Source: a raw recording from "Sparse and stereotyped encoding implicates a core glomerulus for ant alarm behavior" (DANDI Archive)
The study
The authors image calcium in the antennal lobe, the brain's first smell centre, of living clonal raider ants (Ooceraea biroi) while giving alarm pheromones, general odorants or paraffin oil (control). They ask how alarm pheromones are represented across glomeruli and how alike this is between individuals.

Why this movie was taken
It is one of many single-odour trials, not chosen for its content; the same ant has other trials. An adult worker (91-98 days) expressing GCaMP6s in olfactory sensory neurons (ObirOrco-QF2, 15xQUAS-GCaMP6s; also ie1-DsRed) received 3% 4-methyl-3-heptanone, an alarm pheromone, from 2.3 to 7.3 s. Two-photon, right lobe; up is lateral, right anterior, but the picture may be rotated or mirrored. Left: fluorescence of sensory axons, brighter when calcium rises; dim planes were brightened. Right: largest dF/F among planes against the first two volumes, black 0% or less, white +273%; falls are not shown. Maximum projection of 8 of 33 planes (35-140 µm deep, 15 µm apart), so depth is lost. 40 volumes, about 1.2 s apart, 0-47.18 s; 0.385 µm per pixel. Sideways shifts were corrected per plane, bleaching and depth drift were not; movement can cause speckle, patches or bright edges at right.

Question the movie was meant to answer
Does fluorescence in the antennal lobe change around the odour pulse, and if so where, when and for how long?

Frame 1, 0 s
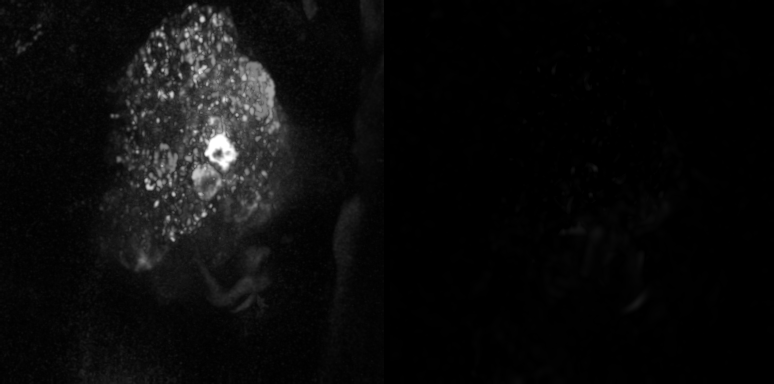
This is the right antennal lobe of a living clonal raider ant, where axons of olfactory sensory neurons arrive from the antenna. In insects generally, neurons with the same odorant receptor converge on the same glomerulus, where they contact local interneurons and the projection neurons that carry the signal onward; this ant has roughly 500 glomeruli. Receptors pair with Orco to form odour-gated cation channels, so a matching odour makes the neurons fire, and calcium enters their terminals and drives transmitter release. GCaMP6s sits only in the Orco-expressing neurons, so it reports this sensory input, not the lobe's output. The pulse of 4-methyl-3-heptanone will test which glomeruli the alarm pheromone recruits, and whether few or many.

The odour has not yet arrived, and the lobe is at rest. Its axons are already visible, in rounded, glomerulus-like territories and many small bright puncta, probably terminals or varicosities. One ring-shaped territory with a dark core far outshines the rest, which may mean dense innervation, strong expression or high resting calcium; brightness alone cannot say which. The nearly black dF/F map is expected, since this volume is part of its own baseline; its faint specks and streaks probably reflect slight movement or noise rather than firing.

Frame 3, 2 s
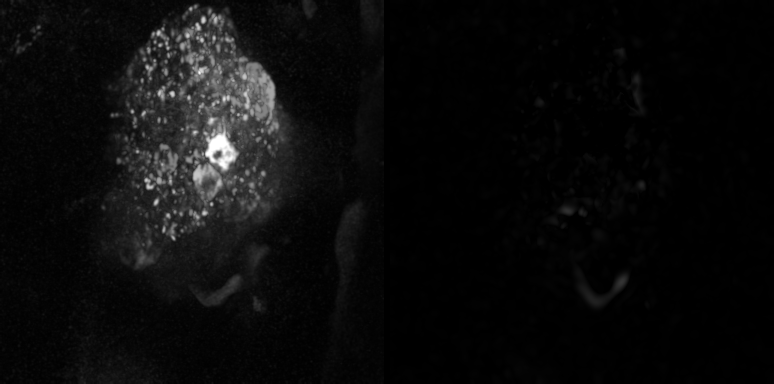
The lobe still shows no convincing odour response, although this third volume falls right around pulse onset (about 2.4 s against 2.3 s). Any pheromone released would have had little time to reach the antenna, open receptor-Orco channels and raise calcium enough for GCaMP6s, which takes a few hundred milliseconds to brighten. The ring-shaped territory, its dimmer neighbour and the scattered puncta keep their brightness and arrangement, so resting sensory input looks steady.

The clearest rise is a V-shaped band outside the glomerular area, below the lobe. That structure has changed shape and position between volumes, while the faint fibres at the lobe's lower edge have also shifted or dimmed. Tissue moving through the imaged planes explains this better than firing, perhaps from muscle or haemolymph pulsation. The faint streak along the lobe's margin and the small patches among the lower puncta are probably movement too. This volume lies outside the baseline pair, so it shows how large such false signals can be.

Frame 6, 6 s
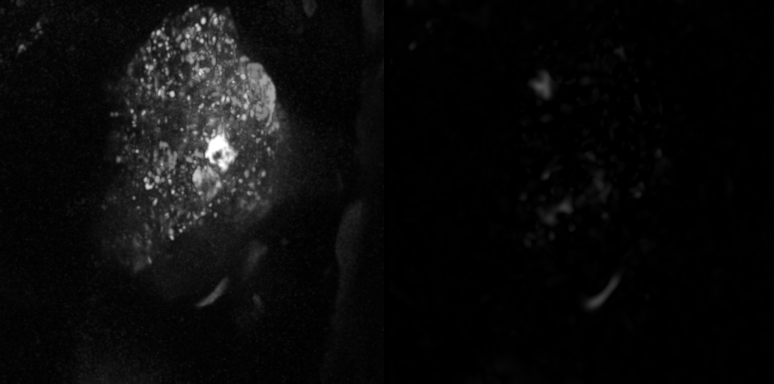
A small part of the lobe is probably now receiving pheromone-driven input. During the pulse, a compact, roughly glomerulus-sized patch rises on the lobe's nominally lateral, posterior side. It is absent at about 3.6 s, reaches about 40% at 4.8 s and 55% at 6 s, and keeps much the same outline. Odour travel to the antenna, receptor-Orco opening and GCaMP6s brightening could together account for the delay of one to two seconds. Neurons sharing one or a few receptor types would then be sending calcium-triggered output into one or a few glomeruli.

The V-shaped structure below the lobe became a single crescent meanwhile, so tissue moved there. Around the patch, however, the bright puncta stay in place while the diffuse fluorescence between them rises by about half, which favours calcium over displacement; a small local depth shift is not excluded. The patches among the lower puncta are weaker candidates, since one was already present at 2.4 s. A faint, diffuse rise lies over the ring's dimmer neighbour. The ring stays bright without a comparable rise, and most of the lobe remains quiet.

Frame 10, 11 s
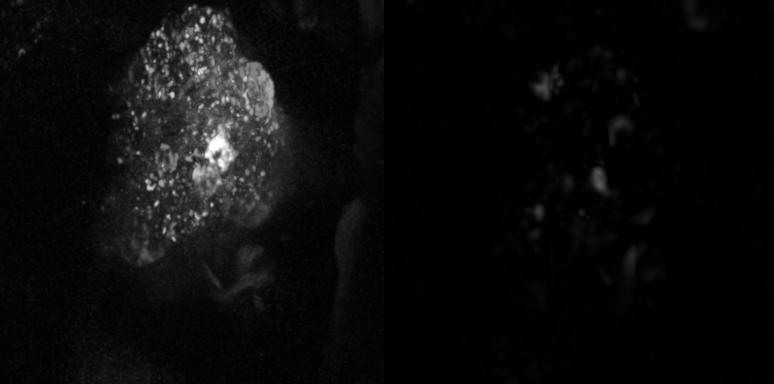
Pheromone-driven input is probably now building in a second place and outlasting the pulse, which ended at 7.3 s. In the dim core of the ring's dimmer neighbour, a rise that was diffuse and faint at 4-6 s becomes compact and reaches about 60% by 8.5-11 s. The first lateral, posterior patch peaks at 7-8.5 s, as the pulse ends, and eases to about 50% by 11 s, which is how odour-driven input should behave. If both are responses, they probably mark different sensory neuron types, one slower to rise. Lingering odour, continued firing and slow GCaMP6s decay could all prolong the signal.

At 11 s the tissue shifts again: the crescent below the lobe gives way to a branched form, and the lobe's lower edge rounds out. The patches among the lower puncta weaken with this shift, so most were probably movement. The two compact patches survive it, which favours calcium without proving it. An arc above the ring, faint before, is clearest during this shift and stays uncertain. Most of the lobe still shows no clear rise.

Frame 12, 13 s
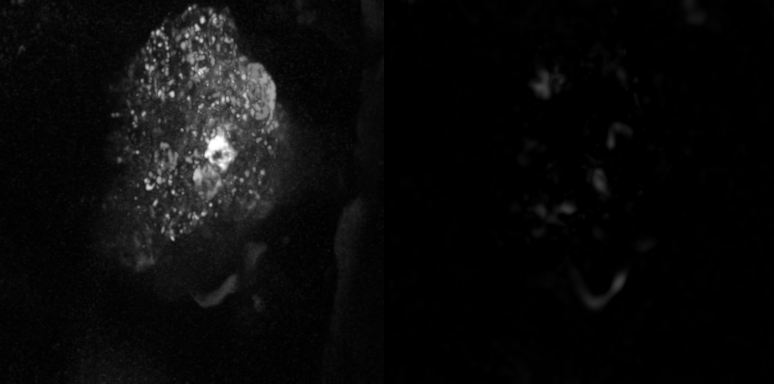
The lobe still carries a small amount of pheromone-driven input nearly 6 s after the pulse ended, although tissue movement is again mixed into it. The lateral, posterior patch persists in the same place at about 45%, which fits lingering odour, prolonged firing or slow calcium clearance in those terminals.

The patch in the ring's dimmer neighbour holds at 12 s, then dims by about half at 13 s, just as the branched structure below the lobe gives way to a crescent again. That coincidence means the drop cannot be read simply as calcium being pumped out of the axons; part of this patch's earlier brightness may have come from depth shift. Patches among the lower puncta return with the crescent, which strengthens the movement explanation for them.

The arc above the ring survives this change, though its outline narrows, so it is not tied only to the previous tissue position. It could be input at a glomerulus's rim or a displaced edge. No broad recruitment of the lobe appears.

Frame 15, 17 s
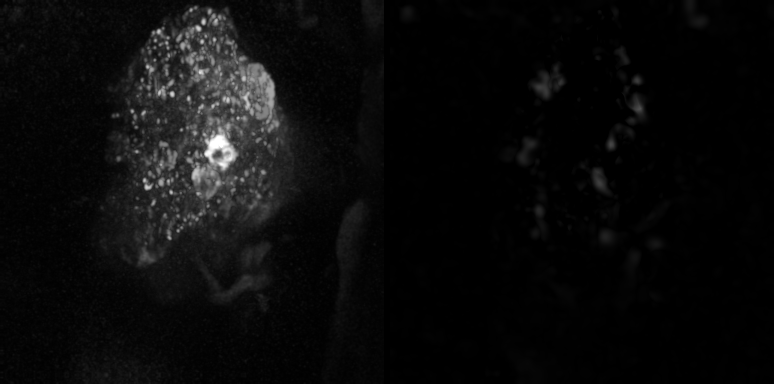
The lobe still holds small, local rises nearly 10 s after the pulse, and the two that began during or just after it behave least like movement. The lateral, posterior patch stays in place at about 40%, though speckled. The patch in the ring's dimmer neighbour keeps much the same brightness as the structure below the lobe goes from crescent to branched by 17 s, so its brightness does not simply follow that shift. Lingering pheromone, continued firing or slow calcium clearance could sustain both.

Spots and curved streaks return by 15 s along the inner border of the large rounded territory at the lobe's anterior side, where a similar streak was visible at 2.4-3.6 s. That first appearance began right at pulse onset, before either candidate glomerulus rose clearly, so a border shifting back and forth explains it better than odour. A patch near the posterior margin gradually strengthens from 13 s; slow tissue drift or late sensory input could cause it. The patches among the lower puncta mostly fade with the shift at 17 s, again favouring movement, and the arc breaks into a spot and a faint rim. Most of the lobe shows no rise.

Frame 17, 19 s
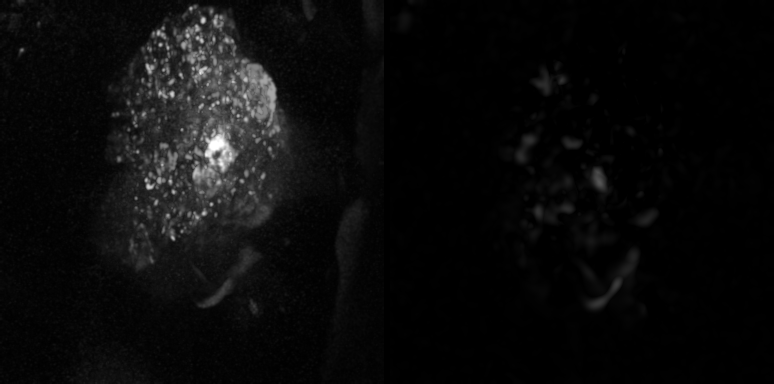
Movement of the lobe dominates this interval, nearly 12 s after the pulse, and no new pheromone-driven input stands out. The structure below the lobe goes from branched to crescent by 18 s, and patches among the lower puncta return with it, as before. By 19 s the ring itself looks distorted, with its bright wall extended and its core displaced. New patches appear at the same moment beyond the ring, on its posterior side and at the lobe's lower anterior edge, so tissue entering the imaged planes explains them better than late firing.

The streaks along the anterior territory fade within about 2 s, which fits rapid, reversible displacement, and the arc above the ring is nearly gone. The lateral, posterior patch weakens and fragments yet stays in place, so it remains the best candidate for lingering calcium. The patch in the ring's dimmer neighbour dims and then roughly doubles by 19 s as the ring distorts, so movement now clearly contributes to its brightness.

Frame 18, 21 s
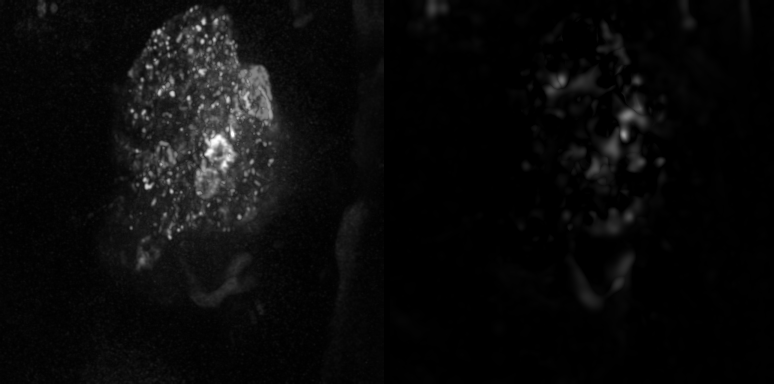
The lobe is displaced more strongly than at any earlier point, which explains the new rises better than a second wave of sensory firing about 14 s after the pheromone pulse. At 21 s the lobe's outline narrows, the anterior territory becomes angular and the ring regains its dark core, while its dimmer neighbour reappears as a separate ring. Irregular patches rise across the lobe at the same time, and faint ones appear outside it. The brightest lie between the ring and the anterior territory, next to a newly visible bright spot, so axons entering the imaged planes are a likely source; late calcium entry cannot be excluded.

The lateral, posterior patch keeps its place but changes shape and gains an extension, so calcium and movement are now hard to separate there. The compact patch in the ring's dimmer neighbour gives way to irregular pieces, so the state of its input cannot be judged while the tissue is displaced.

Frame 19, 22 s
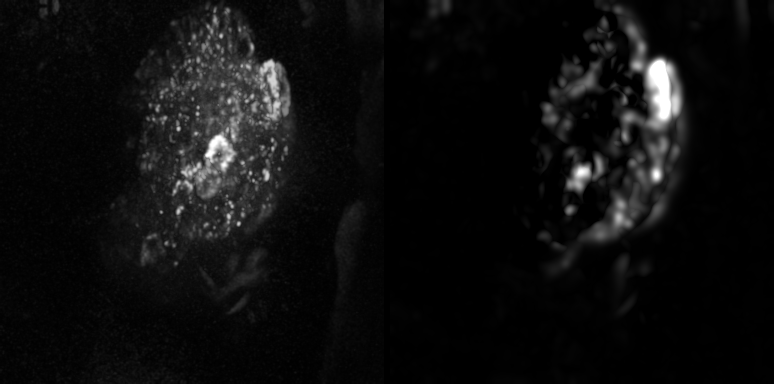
The ant's brain moves sharply in this interval, about 15 s after the pulse ended, and the strongest dF/F signal so far is best explained by that movement, not by a burst of sensory firing. The anterior territory moves outward and looks narrower, and its saturated dF/F patch sits where its labelled axons now occupy previously dark space. A bright rim follows the lobe's newly bulging anterior and lower edge, which fits a displaced boundary better than selected glomeruli. The ring stays nearly in place, so the lobe's planes or regions are shifting unequally; muscle contraction is a possible cause.

The territory also looks somewhat brighter in raw fluorescence, so some calcium entry cannot be ruled out. Puncta clustering beside the ring's dimmer neighbour accompany another new patch, probably axons entering the planes. The lateral, posterior patch is now lost among irregular pieces, so lingering pheromone input can no longer be followed there.

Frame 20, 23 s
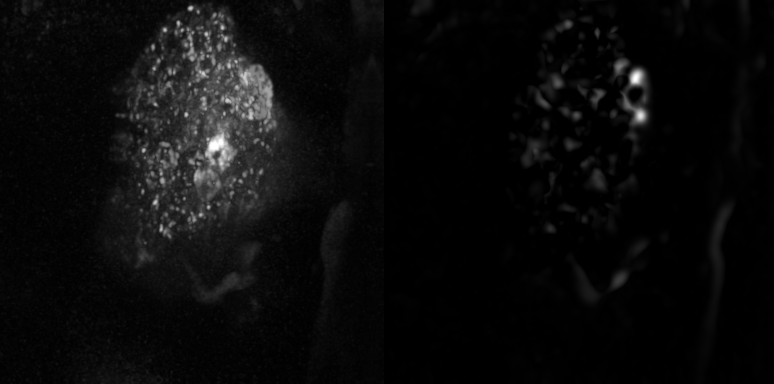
The ant's brain swings back within one volume, and the apparent activation of the anterior territory collapses with it, about 16 s after the pulse ended. This territory shifts back toward the posterior side and becomes rounder and broader, while its saturated dF/F patch shrinks to two spots on its outer border around a gap with no rise. The rim along the lobe's anterior and lower edge disappears at the same time. GCaMP6s usually dims over about a second or more after strong firing, so a loss this abrupt, tied to tissue return, supports displacement over calcium being cleared.

The recovery is incomplete: the ring's core looks filled in, the structure below the lobe is V-shaped again, and a faint streak rises along tissue well outside the lobe, where sensory input cannot explain it. Weak fragments scattered across the lobe fit misaligned puncta. The lateral, posterior patch does not re-emerge distinctly, so whether pheromone-driven calcium persists there remains unknown.

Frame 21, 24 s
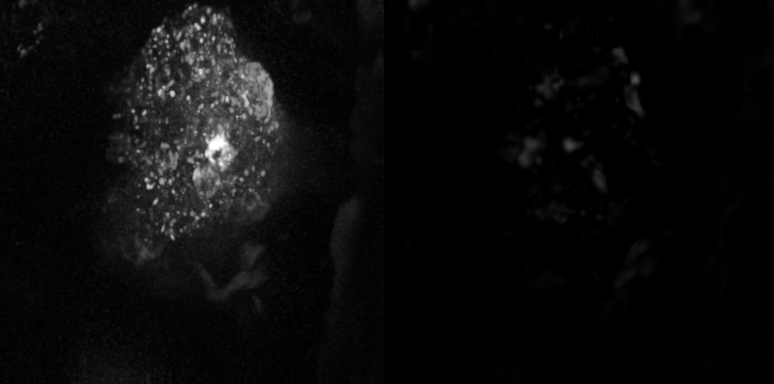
The lobe settles close to its resting position nearly 17 s after the pulse ended, and most of the apparent activity vanishes with the movement. The two intense spots on the anterior territory's outer border are gone, leaving a weak strip along its inner border. The scattered fragments mostly fade in the same volume, as does the streak outside the lobe. Sensory terminals and non-olfactory tissue losing signal together fits realignment, not calcium clearance across many neuron types. The ring's dark core is visible again and the structure below the lobe is branched, so the tissue is back near an earlier position.

With the tissue realigned, the lateral, posterior patch is readable again, in its former place at about 20%. That continues the decline from nearly 60% at the end of the pulse, so pheromone-driven calcium has probably been fading slowly there, hidden by the movement. The patch in the ring's dimmer neighbour also returns, at about 25%. Two others have a different history: a posterior patch that grew from 13 s onward, and a compact one beside the ring, on its posterior side, that appeared only around the movement. Displacement could explain both, and there is still no broad recruitment.

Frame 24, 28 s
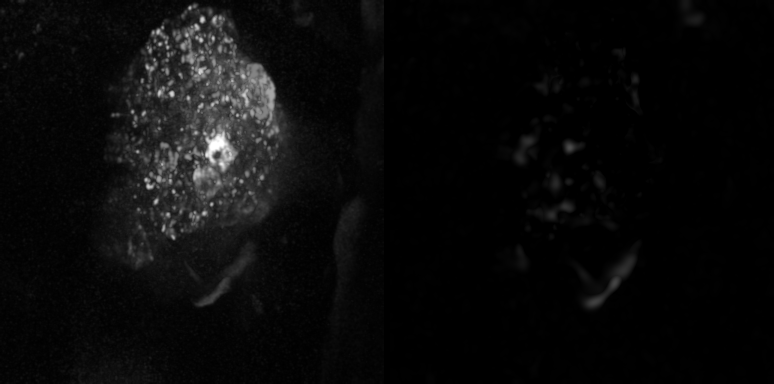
The lobe rests quietly for about 3 s and then shifts again, with no sign of renewed pheromone input some 21 s after the pulse ended. From 24 to 27 s the structure below the lobe stays branched. At 28 s it snaps back to a crescent, and its dF/F rise returns together with the patches among the lower puncta, the pairing seen several times before. The strip along the anterior territory's inner border weakens in the same volume, so it may also depend on tissue position.

The lateral, posterior patch holds near 20% to 27 s and dips at 28 s, while the raw fluorescence there stays about a fifth above rest. That fits slow fading of the input that began during the pulse, through lingering odour, continued firing or slow calcium clearance. The patch in the ring's dimmer neighbour also remains, at about 20%. The posterior patch and the newer one beside the ring hold through both tissue states with little decline. A plateau is unlike calcium clearing after a brief odour, so an offset left by movement probably explains these two best, although the posterior one began before the large movement and sustained input remains possible.

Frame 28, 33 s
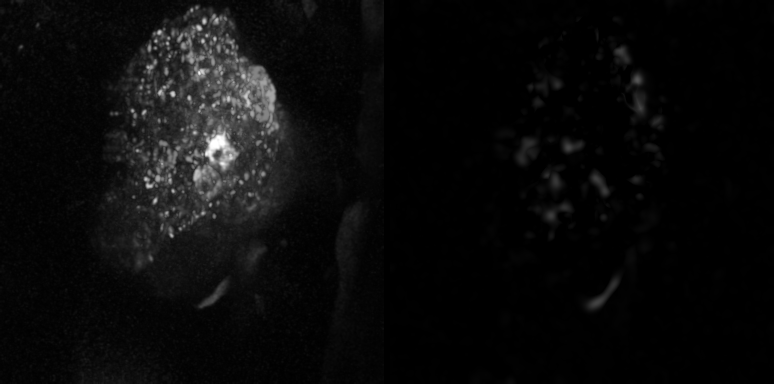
The lobe shows no renewed pheromone input up to about 25 s after the pulse ended, but the first response is probably still fading. The lateral, posterior patch eases to about 14% by 33 s in the same place, as expected if calcium there is falling slowly. The posterior patch and the one beside the ring barely change through 33 s, so for them a tissue offset remains likelier. The patch at the ring's dimmer neighbour is less steady: it swells at 30 s, shrinks by 31 s and lengthens at 33 s, so small displacements now modulate whatever calcium remains there.

The strip along the anterior territory's inner border returns at 29 s while the structure below the lobe is V-shaped, so it does not follow that structure's state. At 33 s the strip strengthens and small spots appear along the anterior side, just as the ring's core partly fills in and the structure below shortens. Axons shifting through the planes probably explain this, although weak spontaneous firing cannot be excluded.

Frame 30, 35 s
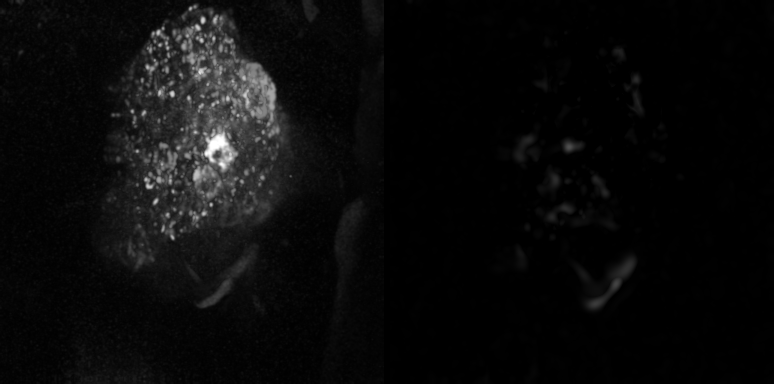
The lobe shows no new pheromone input nearly 28 s after the pulse ended, and the small rises along its anterior side prove brief. The spots there largely fade within one volume, and the strip on the anterior territory's inner border weakens but stays, while the structure below the lobe changes from a crescent to a V. That joint change supports axons slipping back out of the imaged planes, although the speed alone would not rule out a short burst of weak firing.

The lateral, posterior patch falls below 10% by 35 s, the late part of a decline under way since the pulse ended, which fits calcium returning to rest in those terminals. The patch at the ring's dimmer neighbour, the other one that rose around the pulse, also dims, to less than 20%. The patch beside the ring holds, while the posterior one dims slightly, so these later arrivals do not share that course. The patches among the lower puncta rearrange into an arc while the structure below stays V-shaped, so they do not depend strictly on its crescent form.

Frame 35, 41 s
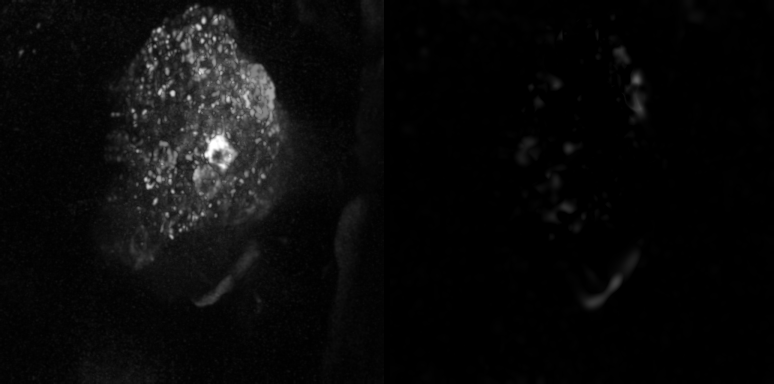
The lobe shows no broad or renewed pheromone response up to about 34 s after the pulse ended, and its first response has returned to rest. The lateral, posterior patch fades to about 3% by 39 s; the weak spots seen there at 40-41 s lie around its old outline and are probably small displacements. The patch at the ring's dimmer neighbour flickers, fading at 39 s, returning weakly at 40 s and gone at 41 s, which looks like small movements on top of a slow decline. The posterior patch and the one beside the ring persist, slightly weaker.

The rise along the anterior territory's inner border keeps fluctuating. It strengthens at 36 s, weakens at 38-39 s and strengthens again at 40-41 s. Such swings could be brief spontaneous firing, yet their thin, curved outlines look more like a shifted border than a filled glomerulus. The structure below the lobe goes from a V to a single band by 39 s without matching them, so any displacement must be partly local or at another depth.

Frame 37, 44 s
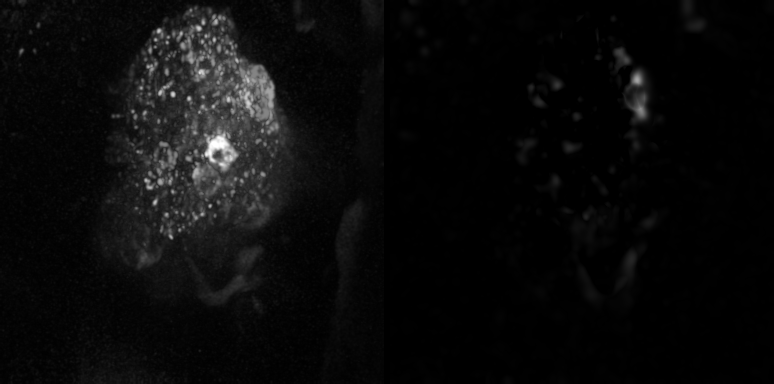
The lobe gives no sign of renewed alarm-pheromone input more than 36 s after the pulse ended, but the rise along the anterior territory's inner border strengthens through 42 and 44 s. It now outlines a small loop with two brighter ends, while the territory shows no obvious matching brightening in raw fluorescence. A slowly displaced border remains the likeliest cause, though weak spontaneous firing is possible. I leaned too heavily on its hollow shape: in honeybees, sensory axons end mainly in a glomerulus's outer layer, so real input could also look like a rim.

Tissue below the lobe changes from a single band to a branched V, the lobe's lower edge rounds out, and most patches among the lower puncta break up or fade, again favouring movement there. The posterior patch and the one beside the ring persist. Lateral, posterior spots form a weak curved cluster, too late to link confidently to the odour.

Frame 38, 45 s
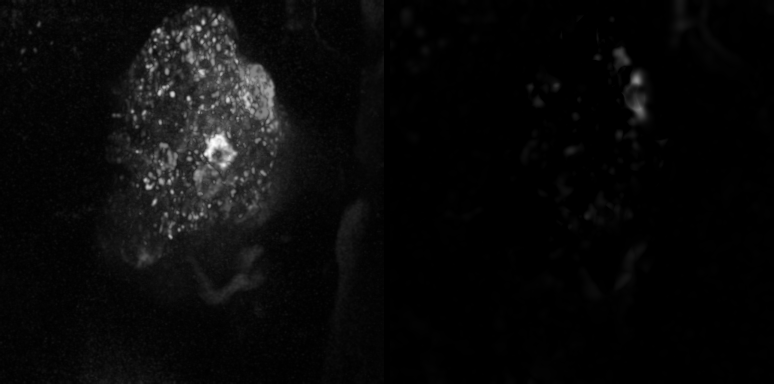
The lobe still shows no pheromone-driven input more than 37 s after the pulse ended, and this interval looks like another small tissue shift. The rise along the anterior territory's inner border weakens slightly but keeps its loop and two brighter ends, while the territory itself looks much the same in raw fluorescence. A displaced border remains likelier than firing, though the loss is slow enough for some calcium clearance.

The posterior patch, already slipping from about 25% near 30 s to 10%, halves again to a faint outline within this volume. A slow decline alone could be late calcium clearance, but the extra drop coincides with other tissue changes, so realignment probably contributes. Faint curved streaks rise outside the lobe at the same time, where fibre-like tissue has come into view, and the lobe's lower anterior edge and the ring's dark core lose definition. The patch beside the ring persists weakly, and the lateral, posterior cluster breaks into spots.

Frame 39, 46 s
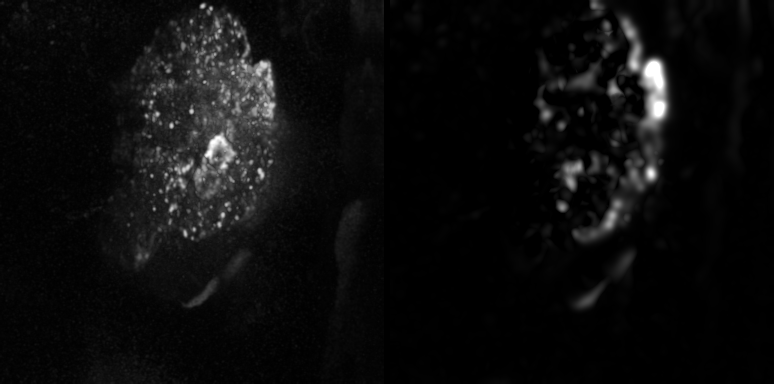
The ant's brain moves sharply again about 39 s after the pulse ended, and this strong dF/F rise is best explained by displacement, as at 22 s, not by late pheromone input. Within one volume the lobe's posterior margin draws inward, the anterior territory narrows and becomes angular, and a nearly continuous bright rim appears along the lobe's anterior and lower edge. Such a rim fits labelled axons pushed into previously dark space; odour-driven firing should instead fill particular glomeruli.

The saturated patch lies on the anterior territory's outer border, yet the territory is not clearly brighter in raw fluorescence, and the ring and many puncta look dimmer. The ring stays roughly in place but its dark core blurs, so parts or depths of the lobe again move unequally. The loop on the territory's inner border vanishes with this shift, supporting its reading as a displaced edge. Muscle contraction may drive the movement; some calcium entry could be hidden beneath it.

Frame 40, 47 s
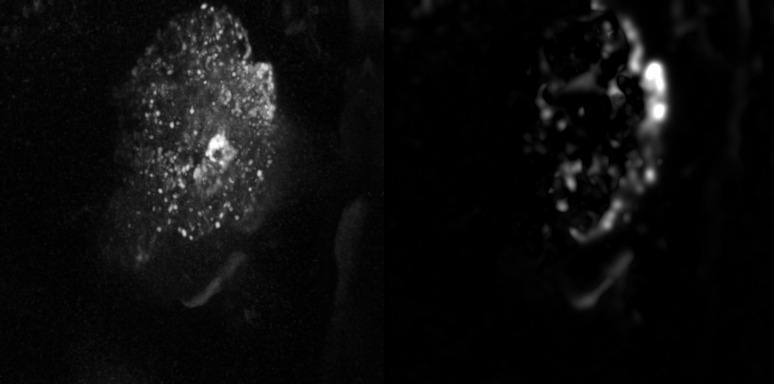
The ant's brain stays displaced as the recording ends, about 40 s after the pulse ended, so the strong rise still does not point to late pheromone input. The anterior territory remains narrow and angular. The rim along the lobe's anterior and lower edge keeps almost the same outline, only slightly weaker. At 23 s a similar rise collapsed as the tissue swung back; here both the lobe's shape and the rise hold, which again ties the signal to position. The ring's dark core reappears while the outer edge stays shifted, so depths or regions probably settle separately.

Overall, the alarm pheromone recruits no broad area in these planes, in keeping with the sparse responses reported for older ants (PMC11265976). The lateral, posterior patch is probably real sensory input: it rose during the pulse, peaked as the pulse ended and faded to rest by about 39 s. The patch in the ring's dimmer neighbour rose more slowly, peaked near 12 s and was gone by 41 s; it is a weaker case because movement disturbed it. Other patches, including the later one beside the ring, began too late or followed tissue position. Responses in unshown planes, or decreases, could have been missed.

